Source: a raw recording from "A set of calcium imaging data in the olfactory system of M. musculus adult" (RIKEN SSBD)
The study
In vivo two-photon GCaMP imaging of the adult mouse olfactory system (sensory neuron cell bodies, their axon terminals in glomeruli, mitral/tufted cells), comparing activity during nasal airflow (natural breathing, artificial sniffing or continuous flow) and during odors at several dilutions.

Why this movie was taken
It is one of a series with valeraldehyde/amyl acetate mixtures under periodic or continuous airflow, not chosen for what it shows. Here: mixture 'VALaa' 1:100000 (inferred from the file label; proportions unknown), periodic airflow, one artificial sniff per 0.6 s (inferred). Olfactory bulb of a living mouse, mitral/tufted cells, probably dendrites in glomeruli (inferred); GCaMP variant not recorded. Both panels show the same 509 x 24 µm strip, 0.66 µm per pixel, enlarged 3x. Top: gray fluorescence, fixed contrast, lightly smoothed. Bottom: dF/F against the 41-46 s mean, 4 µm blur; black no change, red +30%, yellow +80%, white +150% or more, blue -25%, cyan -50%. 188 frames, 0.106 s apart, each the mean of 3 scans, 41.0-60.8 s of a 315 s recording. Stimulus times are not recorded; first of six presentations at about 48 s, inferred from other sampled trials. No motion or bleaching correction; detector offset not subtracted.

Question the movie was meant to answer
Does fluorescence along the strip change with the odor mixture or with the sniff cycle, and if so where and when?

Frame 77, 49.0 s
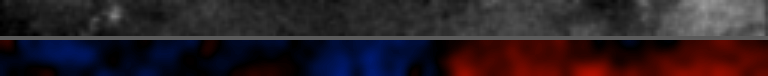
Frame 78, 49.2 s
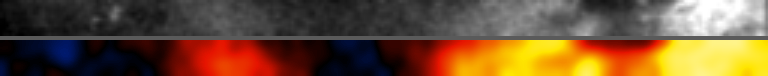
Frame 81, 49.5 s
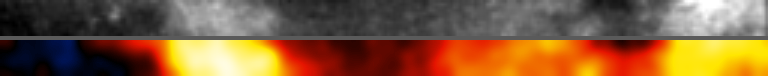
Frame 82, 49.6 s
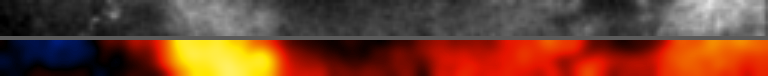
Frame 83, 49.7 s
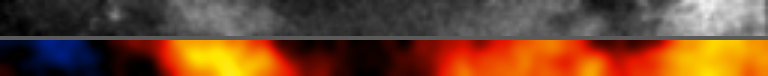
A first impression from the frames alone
Two glomeruli treat the second odor pulse in opposite ways: one repeats in full, the other only pauses in its decline. Frames and measured notes: the bright end territory reaches about 120% at 49.3 s and about 123% at 49.8 s. The late starter reaches about 130% (core 150% or more) at 49.4 s, only holds near 60% at 49.8-50.0 s, and is at baseline by 50.6 s while the end territory is still strongly active. Its onset also lags by about 0.1 s. Inference: a weakly activated glomerulus would not reach the largest relative peak, so low affinity alone explains this poorly. Strong short-term depression of its sensory terminals, receptor adaptation, or recruited inhibition could make it report odor onset while the end territory reports ongoing sniffs. It could also follow a mixture component that arrives and leaves on a different schedule.

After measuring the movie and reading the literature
One glomerulus's fading second response depends on airflow
In one field of a mouse's smell centre, one odor-responsive spot faded to a shoulder at the second sniff while a neighbour responded in full (2 of 2 sniffing movies), but under steady airflow the same spot gave a clear second response about four fifths as large (2 of 2 movies), so it is not simply a one-shot detector of odor onset.

The cause is untested: no measurement of odor in the nose, sensory-terminal movie, single-odor movie or inhibition block was available. What follows is one glomerulus in one field, four movies, one presentation each.

The contrast is real. In the main movie a dim territory left of centre rises about 0.1 s after its neighbours, peaks at 126%, and at the next sniff only holds at 55-58% before returning to baseline. Its second response is 0.46 of the first, with no resolvable second peak (1.4 SD), while an unclipped neighbour repeats at 0.96 with a 9.6 SD rebound. Ten blocks within the territory agree (0.43-0.51). Movement, clipping and spill-over do not explain it, and frame averaging was identical in movies that lack it.

The other movies narrow the claim. Under sniffing with the mixture label swapped, the shoulder returns (about 0.53): 2 of 2. Under continuous airflow the field shows two bumps about 0.64 s apart, presumably two odor pulses, and the late territory follows both, at 0.82 and 0.83: the shoulder is absent in 2 of 2. A fixed one-shot onset detector is therefore unlikely. The similar shapes with either label argue against a component on its own schedule, though proportions are unknown.

The trough is the clue. Under sniffing the late territory falls only to 0.43-0.53 of its peak, against 0.36 in the neighbour; under steady flow it falls to 0.13-0.20, against 0.42. It has little or no sniff rhythm before odor; the neighbours have a strong one that vanishes under steady flow. I infer that odor retained between sniffs keeps this glomerulus partly driven and adapted, and that steady clean air lets it reset.

A model test supports this only in part. Driven by the neighbour's input, a fixed readout, depression alone and retention alone all fit worse (cost 0.166, 0.128, 0.138) than both together (0.069). But the combined model predicts a second steady-flow pulse of about 0.57 where 0.82 is seen, its recovery time hit its limit, and its airflow rule was built in. Falling concentration at a less sensitive receptor, and inhibition, remain open. I put the reading at 0.45.

The source text was not accessible; figures 7 and S7 of what is probably Iwata et al. 2017 may plot these traces. The nearest paper opened, PMC8059884, reports glomeruli that adapt across inhalations and lose sniff coupling as concentration rises, beside others that do not. What is left as new is the switch with airflow in one glomerulus. The remaining five presentations and a measured odor trace would decide whether it is more than nasal transport.

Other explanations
1. Fixed short-term depression or a hard-wired onset detector. For: shoulder in 2/2 sniffing movies; adding depression improves the fit (cost 0.166 to 0.128). Against: the glomerulus gives 0.82-0.83 at about 0.64 s under steady flow, close to the 0.60 s sniff period; depression alone predicts about 0.57 in movie 27 (21 of 37) and, in movie 28, a second peak (14 to 22) that is not seen. Depression sustained by continued drive is not excluded; fixed form about 0.07.

2. Low sensitivity plus falling odor concentration, masked by saturation in the right/end territories. For: late onset, no tail, right territory declining from the third sniff. Against: does not explain the filled-in trough; right first peak is 4-8% higher under steady flow, so not at a hard ceiling. Fixed threshold readout fitted to steady flow (R2 0.95) gives only 0.57-0.66 under sniffing; fitted to sniffing it gives 0.74-0.84 there. About 0.22 as sole cause.

3. Recruited inhibition, stronger under sniffing. For: timing would fit. Against, weakly: the late minimum after the response is -3 to -4% of peak in all four movies, no deeper under sniffing. Not tested directly; about 0.15.

4. A mixture component on its own schedule. For: two odors. Against: swapping the label leaves the late shape nearly unchanged under both airflows; proportions unknown. About 0.08.

5. Motion, clipping, spill-over, averaging or scan order. Not supported; about 0.03.

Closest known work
Nearest opened: PMC8059884 (passages), glutamate imaging on mouse mitral/tufted dendrites in glomeruli over repeated inhalations. Same: glomeruli adapt, facilitate or stay constant over inhalations; higher concentration makes many strongly adapting and lowers sniff coherence (0.86 to 0.56); for one odor some glomeruli are sniff-coupled and others tonic. Differs: glutamate in those passages, other odors, no continuous-airflow comparison in the passages read. Left as new: the same glomerulus changing between shoulder and second peak with airflow, in one field.

PMC6397952 (passages): mitral/tufted responses depend on concentration in the previous sniff. Same: history dependence. Differs: spikes, imposed concentration steps.

PMC6597857 (passages): artificial inhalation with calcium imaging, at 0.25 Hz to minimise adaptation. Differs: single-inhalation averages.

PMC7378796 (passages): variable sniff locking of input and output. Differs: no paired-sniff odor test in the passages read.

PMC4585128 (abstract opening only): habituation after 30 s odor; much slower.

Lecoq et al. 2009, PMC6666444 (tried, not available): peripheral adaptation at high concentration in glomeruli, known only from its title and citations; perhaps the nearest mechanism.

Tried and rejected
Spill-over, movement and clipping, and unevenness within the territory (10 blocks per movie), rejected as causes. A fixed readout of the neighbour's drive was rejected as sufficient; depression alone and retention alone also fit poorly, and both together fit best but miss the second steady-flow pulse.

A first automatic peak search took the second peak as the first for the right and end territories of movie 26, corrected with fixed windows in a check. Those windows fell on the falling flank for the late territory in movies 28 and 26 (0.49, 0.67), so late ratios there come from a check. In movie 26 the late trace has no trough or second peak, so 0.53 is the level at the neighbour's second peak. Grey-panel dF/F is inflated by an unknown offset (374% against 126% in colour), so grey is used for ratios and for fluorescence changes compared across movies, not for percentages. The claim that the largest relative peak rules out low affinity is rejected: it depends on dim resting fluorescence.

